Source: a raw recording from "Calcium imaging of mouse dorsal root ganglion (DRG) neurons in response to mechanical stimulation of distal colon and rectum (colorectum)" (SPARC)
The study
The authors record mouse dorsal root ganglion (DRG) neurons while stimulating the attached distal colon and rectum mechanically (distension, mucosal shear) and chemically, to characterise colorectal sensory neurons and map which ganglia hold them.

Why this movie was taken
It is one of many recordings, made across ganglia, mice and stimuli. It shows the T12 DRG of a female mouse (14.8 weeks, saline group), live ex vivo and still connected to the colorectum. The stimulus, read from the file name, is fluid flow along the colorectal lining; its onset is not recorded. VGLUT2 sensory neurons express GCaMP6f (brighter when calcium rises); only a small share of a ganglion's neurons serve the colon. Widefield. Top: fluorescence as deposited, reduced in size. Bottom: the same field, aligned, showing each spot's rise over baseline relative to its surroundings (black none, white 4%), lightly smoothed; changes shared by the whole field are hidden, and focus shifts, movement, debris or dust can also light up. 175 frames, one in 12 of 2100, labelled 0 to 34.8 s; brief events can be missed. The record's frame rate and pixel size do not fit this file; scale unknown. "lyr1" may mean a focal layer (unsure). Not chosen for content, so it may be uneventful.

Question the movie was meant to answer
Do any neurons in this ganglion change their calcium signal during mucosal shear, and if so which, when and for how long?

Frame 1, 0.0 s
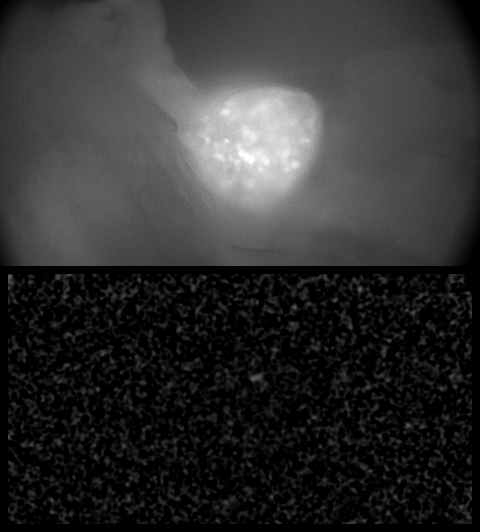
The T12 ganglion is a compact cluster of sensory cell bodies, each with one axon that splits, sending one branch to the periphery and the other to the spinal cord. The band of tissue leaving one end is probably nerve or root. The few neurons here that serve the colon would reach it through the splanchnic nerves. When flow drags on the mucosa, mechanically gated channels in their endings can depolarise them. Spikes then travel toward the cord and can invade the soma, where voltage-gated channels admit calcium and GCaMP6f brightens, typically within a fraction of a second and fading over a second or so. The experiment asks whether any of these cells respond to shear.

At this moment the ganglion looks largely quiet. Bright somata, many of them clustered, stand out against a diffuse glow from out-of-focus cells, but resting brightness also reflects GCaMP6f expression and depth, so it does not identify active neurons. One small patch within the ganglion, away from the brightest cluster, rises faintly above the noise. It could be a neuron with slightly raised calcium, perhaps from spontaneous firing, but a single frame cannot separate that from a small focus shift or movement. No response to shear can be claimed yet.

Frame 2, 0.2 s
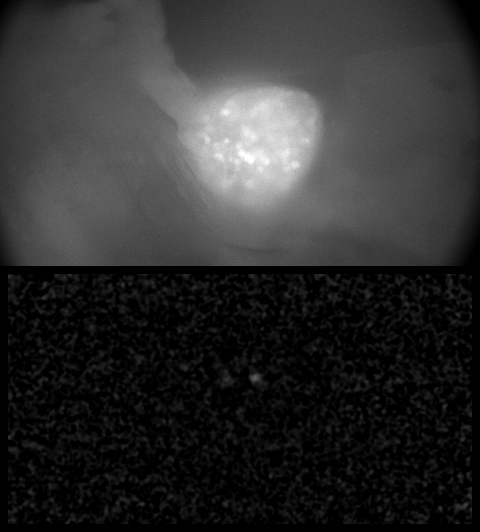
The same small patch of the ganglion still sits above baseline, now compact and roughly soma-sized, so it is less likely to be chance noise. It is still well under half of the 4% scale. It lies in diffuse glow away from the brightest cluster, so it could be a deep or weakly expressing neuron whose calcium is slightly raised, perhaps by a few spontaneous spikes. Because it was already up in the first frame, its onset is unseen, and its clearer outline may owe more to the quieter background than to a further rise in calcium.

A second, much fainter patch now shows beside it, lying over a bright soma nearer the nerve end. That soma may hold slightly raised calcium, but the signal is only just above the flicker, so it is not yet an event. A sideways slip would be expected to light one edge of so bright a cell rather than its middle. The other neurons show no detectable change, and nothing ties either signal to shear.

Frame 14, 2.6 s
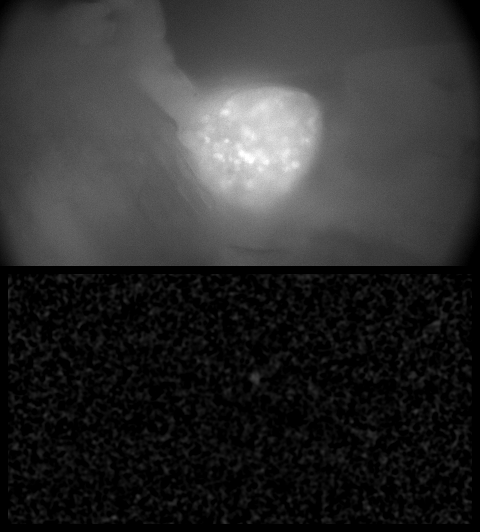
The one raised cell or cell-sized patch loses about a third of its excess signal over the first two seconds, staying in the same place, and is still clearly above the flicker at 2.6 s. If this is calcium, the neuron has only partly cleared a load acquired before recording began, as pumps return calcium to the outside and to the endoplasmic reticulum, helped in other DRG neurons by mitochondria. GCaMP6f in lumbosacral DRG somata usually falls back to baseline within 1-2 s of a spike [PMC6513768], so a signal that outlasts this would fit firing that is tapering off better than a few spikes fired before the start. Sideways movement of the ganglion is far too small to explain the decline, but local bleaching or a slow focus drift could.

The fainter patch over the bright soma toward the nerve fades gradually and is at the level of the flicker by about 2 s, so it does not count as an event. No other neuron rises clearly, so there is still no sign of a new response to shear.

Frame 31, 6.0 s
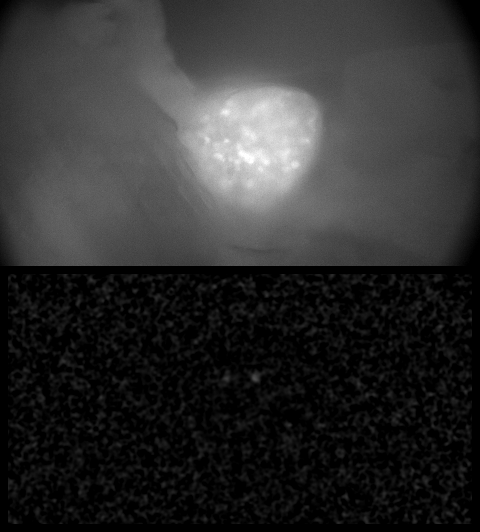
The one raised cell-sized patch stops fading, recovers slightly and holds a plateau. It stays compact and in the same place from 2.6 to 6.0 s, about 1% above its surroundings. If it is calcium, entry now roughly balances extrusion, as would happen with sparse ongoing firing, each spike topping up GCaMP6f before the last has decayed. A neuron that was only clearing an old load should have reached baseline by now. Simple bleaching fits poorly too, but a small lasting focus offset could also hold a spot up.

A second candidate appears on the side of the ganglion away from the nerve. A compact spot at the edge of a bright soma emerges at about 5.2 s, is strongest near 5.8 s and is already weaker at 6.0 s. Such a brief rise suits one or a few spikes, but it is only just clear of the flicker.

The faint patch over the bright soma toward the nerve is also visible again at 6.0 s. It may be a neuron starting to rise, although it has already faded once. Three spots up together could share a cause, so no shear response can be claimed.

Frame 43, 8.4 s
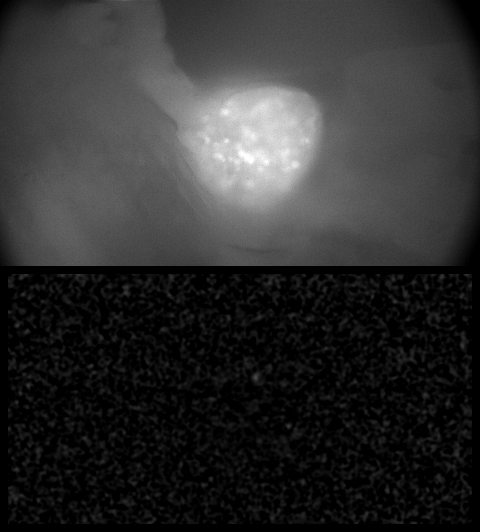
The second candidate neuron, on the side of the ganglion away from the nerve, probably fires again. Its compact spot at the edge of a bright soma falls into the flicker by 6.4 s, builds again from about 7.2 s, peaks near 8.0 s and is fading by 8.4 s. A rise of under a second followed by a fall suits a few spikes reaching the soma, opening voltage-gated calcium channels, and GCaMP6f dimming as calcium is cleared. It comes about two seconds after the first rise, in the same place. It is still weak, but jostling of the bright neighbour is a poor explanation, because the ganglion hardly moves and the rest of that soma's edge does not change.

The first raised patch keeps its plateau, dipping near 6.8 s and recovering, which still allows sparse firing or a lasting focus offset. The patch over the bright soma toward the nerve is back at the level of the flicker by 6.6 s, so I no longer treat it as a neuron starting to rise. With flow onset unknown, a shear response remains unproven.

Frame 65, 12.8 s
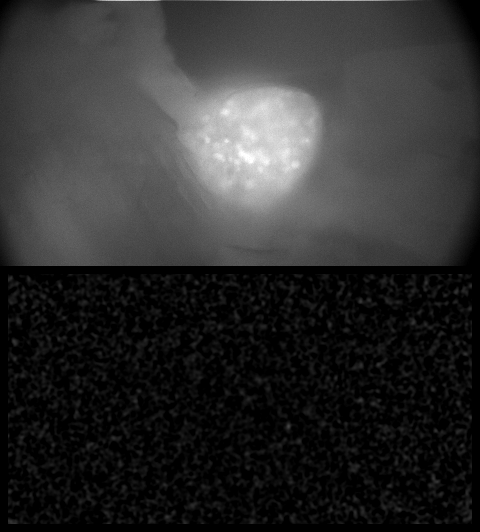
The candidate neuron at the edge of the bright soma, on the side of the ganglion away from the nerve, keeps returning, and more strongly. Its spot is lost in the flicker at about 9.2 s, is back by 9.8 s, peaks at about 11.2 s at roughly 2% over its surroundings, drops to a weak level by 12.2 s and lifts slightly again by 12.8 s. If this is calcium, the neuron fires in sparse, irregular bursts, some arriving before the last has fully cleared. Rises and falls of about a second match GCaMP6f after a few spikes in other DRG somata [PMC6513768]. Tissue movement is too small to produce a change of this size.

The first raised patch leaves its plateau, weakening from about 8.6 s and sinking to the edge of the flicker by about 12 s. Ongoing firing may have tapered off, letting pumps clear the calcium, or a focus offset may have reversed. Another cell-sized area, roughly a soma's width from the flickering spot, starts to brighten very slightly from about 10 s, too weakly to call. There is no sign of a coordinated shear response.

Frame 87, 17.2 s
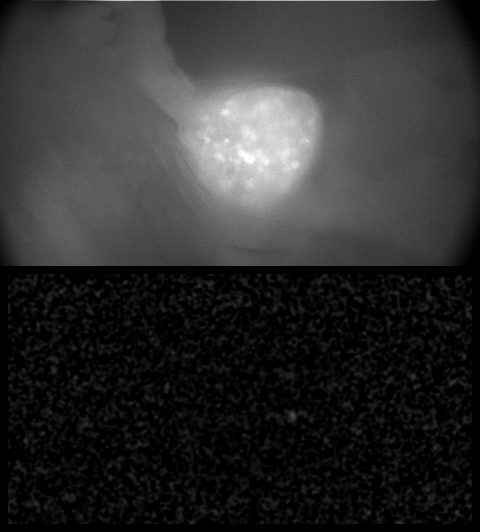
A cell-sized patch of the ganglion is now probably gaining calcium. It lies on the side away from the nerve, roughly a soma's width from the flickering spot seen earlier, so the two are probably not the same signal. It is at the level of the flicker at 14.2 s, hinted at by 15.0 s, distinct at 15.8 s and strongest at about 17 s, though still well under half of the 4% scale. Because the same place had brightened slightly from about 10 s, this looks like a second step up rather than a first onset. If this is a neuron, a climb over about two seconds suits repeated spikes, each admitting calcium through voltage-gated channels before the last load is cleared, better than one brief burst.

The earlier spot at the edge of the bright soma fades by about 13.8 s and is not seen again up to 17.2 s. Sideways movement cannot explain the new patch, but weak signal now flanks it, and a slow local focus change is not excluded. No other neuron joins in, and with flow onset unknown, this rise cannot be tied to shear.

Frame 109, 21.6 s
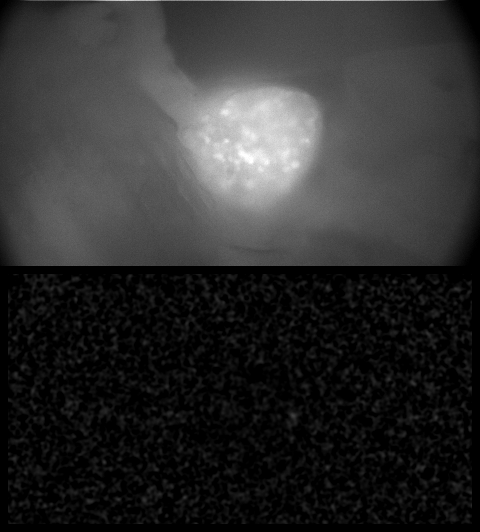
The cell-sized patch on the side away from the nerve stops climbing and holds a low, uneven plateau, so if it is a neuron, calcium entry and removal now roughly balance. It stays in one place from 17.2 to 21.6 s, and its swings are no larger than the flicker and do not mark separate bursts. Lasting about six seconds since it became distinct at 15.8 s, it would need continued firing, because GCaMP6f should fade within a second or two of the last spikes. Slowly adapting afferents elsewhere can fire this way during a maintained stimulus, but spontaneous discharge would look the same, and a lasting focus offset could still hold one spot up.

A different neuron, in the half of the ganglion nearer the nerve, gives a small brief rise. A compact spot is visible from about 20.6 to 21.4 s, roughly 1% above its earlier level, and is gone by 21.8 s. That time course suits one or a few spikes. The spot at the edge of the bright soma may also return faintly near 19.6 to 20.2 s, but this is close to the flicker. Neither can be tied to shear.

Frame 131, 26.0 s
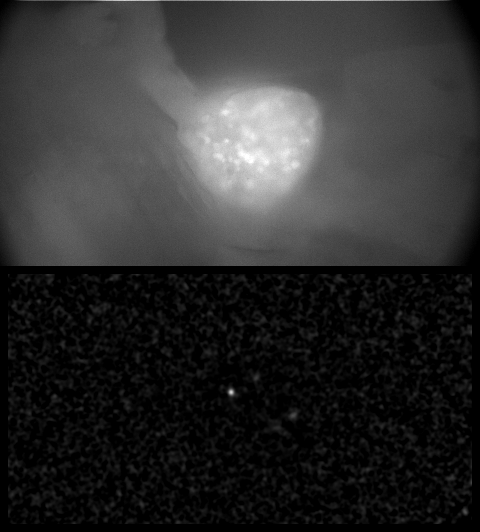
The neuron in the half of the ganglion nearer the nerve that rose briefly at about 21 s now gives the clearest candidate response so far. It lifts just out of the flicker at 24.6 s, is plain by 25.0 s, and by 26.0 s is about 4% brighter than its earlier level and still climbing. A smooth climb lasting more than a second suits repeated spikes invading the soma, each adding calcium before the last load is cleared, as happens in lumbosacral DRG somata when spikes come faster than about one every two seconds [PMC6513768]. The spot is round, the size of the smaller somata, and fixed in place, and the ganglion does not jump, so movement does not explain it.

Two weaker signals start at nearly the same time. A diffuse patch appears beside the longer-lasting patch from 24.6 s, and the patch that was raised at the start of the recording returns from 25.0 s. The longer-lasting patch holds its plateau. Onsets within about half a second, in separate places and with the tissue between them unchanged, could mean shared afferent drive, including shear, or chance. A local focus change is less likely but not excluded, and unknown flow onset leaves the cause open.

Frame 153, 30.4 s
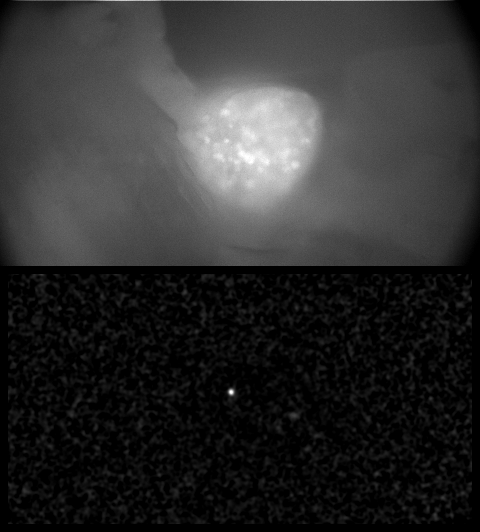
The neuron nearer the nerve goes on gaining calcium until about 27.5 s and then keeps it high, so this is probably sustained firing rather than one brief burst. Its compact, soma-sized signal climbs from about 4% above its earlier level at 26.0 s to about 5.6% by 27.5 s, then changes little to 30.4 s. The rise took about three seconds in all, without the abrupt steps of 3% or more that single spikes usually give in lumbosacral ganglia [PMC6513768]. Spikes too frequent to resolve, blurred by widefield glow, could produce this. So could a slower calcium entry or release. GCaMP6f should dim within a second or two once spikes stop, so some supply of calcium must be keeping pace with the pumps, unless a large load is clearing unusually slowly.

The longer-lasting patch away from the nerve holds its weak plateau. The patch beside it is strongest and most compact from about 28 to 30 s, then weakens but remains faintly visible at 30.4 s. The returning first patch fades over about two seconds and is lost by 28.4 s, a time course that fits calcium clearance after a short burst. Because the strong neuron holds steady as these come and go, shared movement explains it poorly. A slowly adapting shear afferent could behave this way, but so could a spontaneously active neuron.

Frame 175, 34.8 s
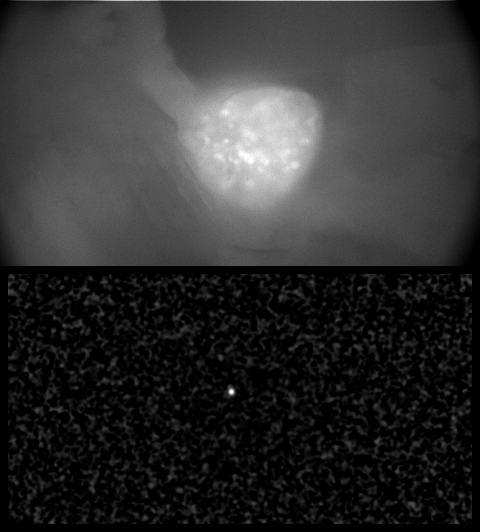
The neuron nearer the nerve holds its calcium high to the end of the recording, which fits sustained firing. Its soma-sized signal stays in the same place and creeps up slightly, from about 5.8% to 6.1% above its earlier level, about ten seconds after it was first distinct, with no decline. That is far longer than GCaMP6f would glow after one brief burst. Entry through voltage-gated channels is the likeliest source, but calcium release from internal stores or slow clearance could contribute, and a lasting local focus change or debris is not fully excluded.

The weak patch away from the nerve declines a little but is still detectable at 34.6 s, and its dimmer look at 34.8 s may only reflect the noisier last frame, so nothing shows that firing stopped. The patch beside it stays near the flicker.

The movie therefore offers one strong candidate, active from about 24.6 s for at least ten seconds, with its recovery unseen. It could be a slowly adapting shear afferent, but without the flow onset or repeat trials of the same cell, spontaneous firing explains it equally well.

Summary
The T12 ganglion holds the cell bodies of sensory neurons, a few of which serve the colorectum. Flow over the mucosa can open mechanically gated channels in their endings. The resulting spikes can invade the soma, admit calcium and brighten GCaMP6f. Most somata here showed no detectable change.

One weak, cell-sized patch was raised from 0.0 s, held a plateau until about 8.5 s, sank to the flicker by about 12 s and returned from 25.0 to about 28 s. A small spot at the edge of a bright soma rose and fell repeatedly between 5.2 and 13.5 s, each time over about a second. The ganglion moved far too little to cause this, so it is probably a neuron firing sparsely. A weak patch on the side away from the nerve brightened slightly from about 10 s, was distinct from 15.8 s and lasted to about the end. A patch beside it was up from 24.6 s and strongest at 28 to 30 s.

The strongest change came from a neuron nearer the nerve. After a small rise at 20.6 to 21.4 s, it climbed from 24.6 s to a plateau at about 27.5 s and ended about 6% above its earlier level at 34.8 s. Sustained firing explains this best, though store release or slow calcium clearance could contribute.

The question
The movie answers this partly. One neuron very probably changed its calcium signal, rising from 24.6 s and staying up for at least ten seconds, so its full duration and recovery are unknown. The first patch, the repeating spot and the longer-lasting patch are probable but weaker candidates. Times follow the labels. The laboratory's published recordings ran at 100 frames per second [PMC6513768], and at that rate every time here would shrink to about 0.6 of its value.

Whether shear caused any of this is not answered. The flow onset is unrecorded and spontaneous activity would look the same. In two other shear recordings of this ganglion, at other focal layers, a different neuron also showed its strongest rise late, after about 22 s in one and 30 s in the other, which would fit a late flow onset but does not prove it. Brief events between the sampled frames, and changes shared by the whole field, would be missed.

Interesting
1. The strong neuron rose over about three seconds and showed no sag. In lumbosacral ganglia a single spike usually gives more than 3%, and GCaMP6f returns to baseline in 1-2 s [PMC6513768]. Here no step between frames exceeded about 1.6%. I am confident of the plateau and unsure of the cause. It was silent in the probable distension recording at the same focal layer, as a mucosal afferent would be, but one trial of each cannot show that. Time-stamped repeat shear, with and without tetrodotoxin on the colorectum, would test it.

2. Three sources rose within about half a second of 24.6 s: the strong neuron, the patch beside the longer-lasting one, and the first patch returning. Shared input is possible. Coupling through satellite glia is less likely, because neuron-glia dye coupling was absent in 3-month mice [PMC9916822] and this mouse is only slightly older. Chance or a local focus change remains possible. A calcium-insensitive reference dye and repeat trials would help.

3. The first patch's location also lit up for more than 20 s in the probable distension recording at the same focal layer. That favours a real neuron that is active without shear, so a long plateau alone is not evidence of a shear response. Recording before any stimulus would show its spontaneous rate.

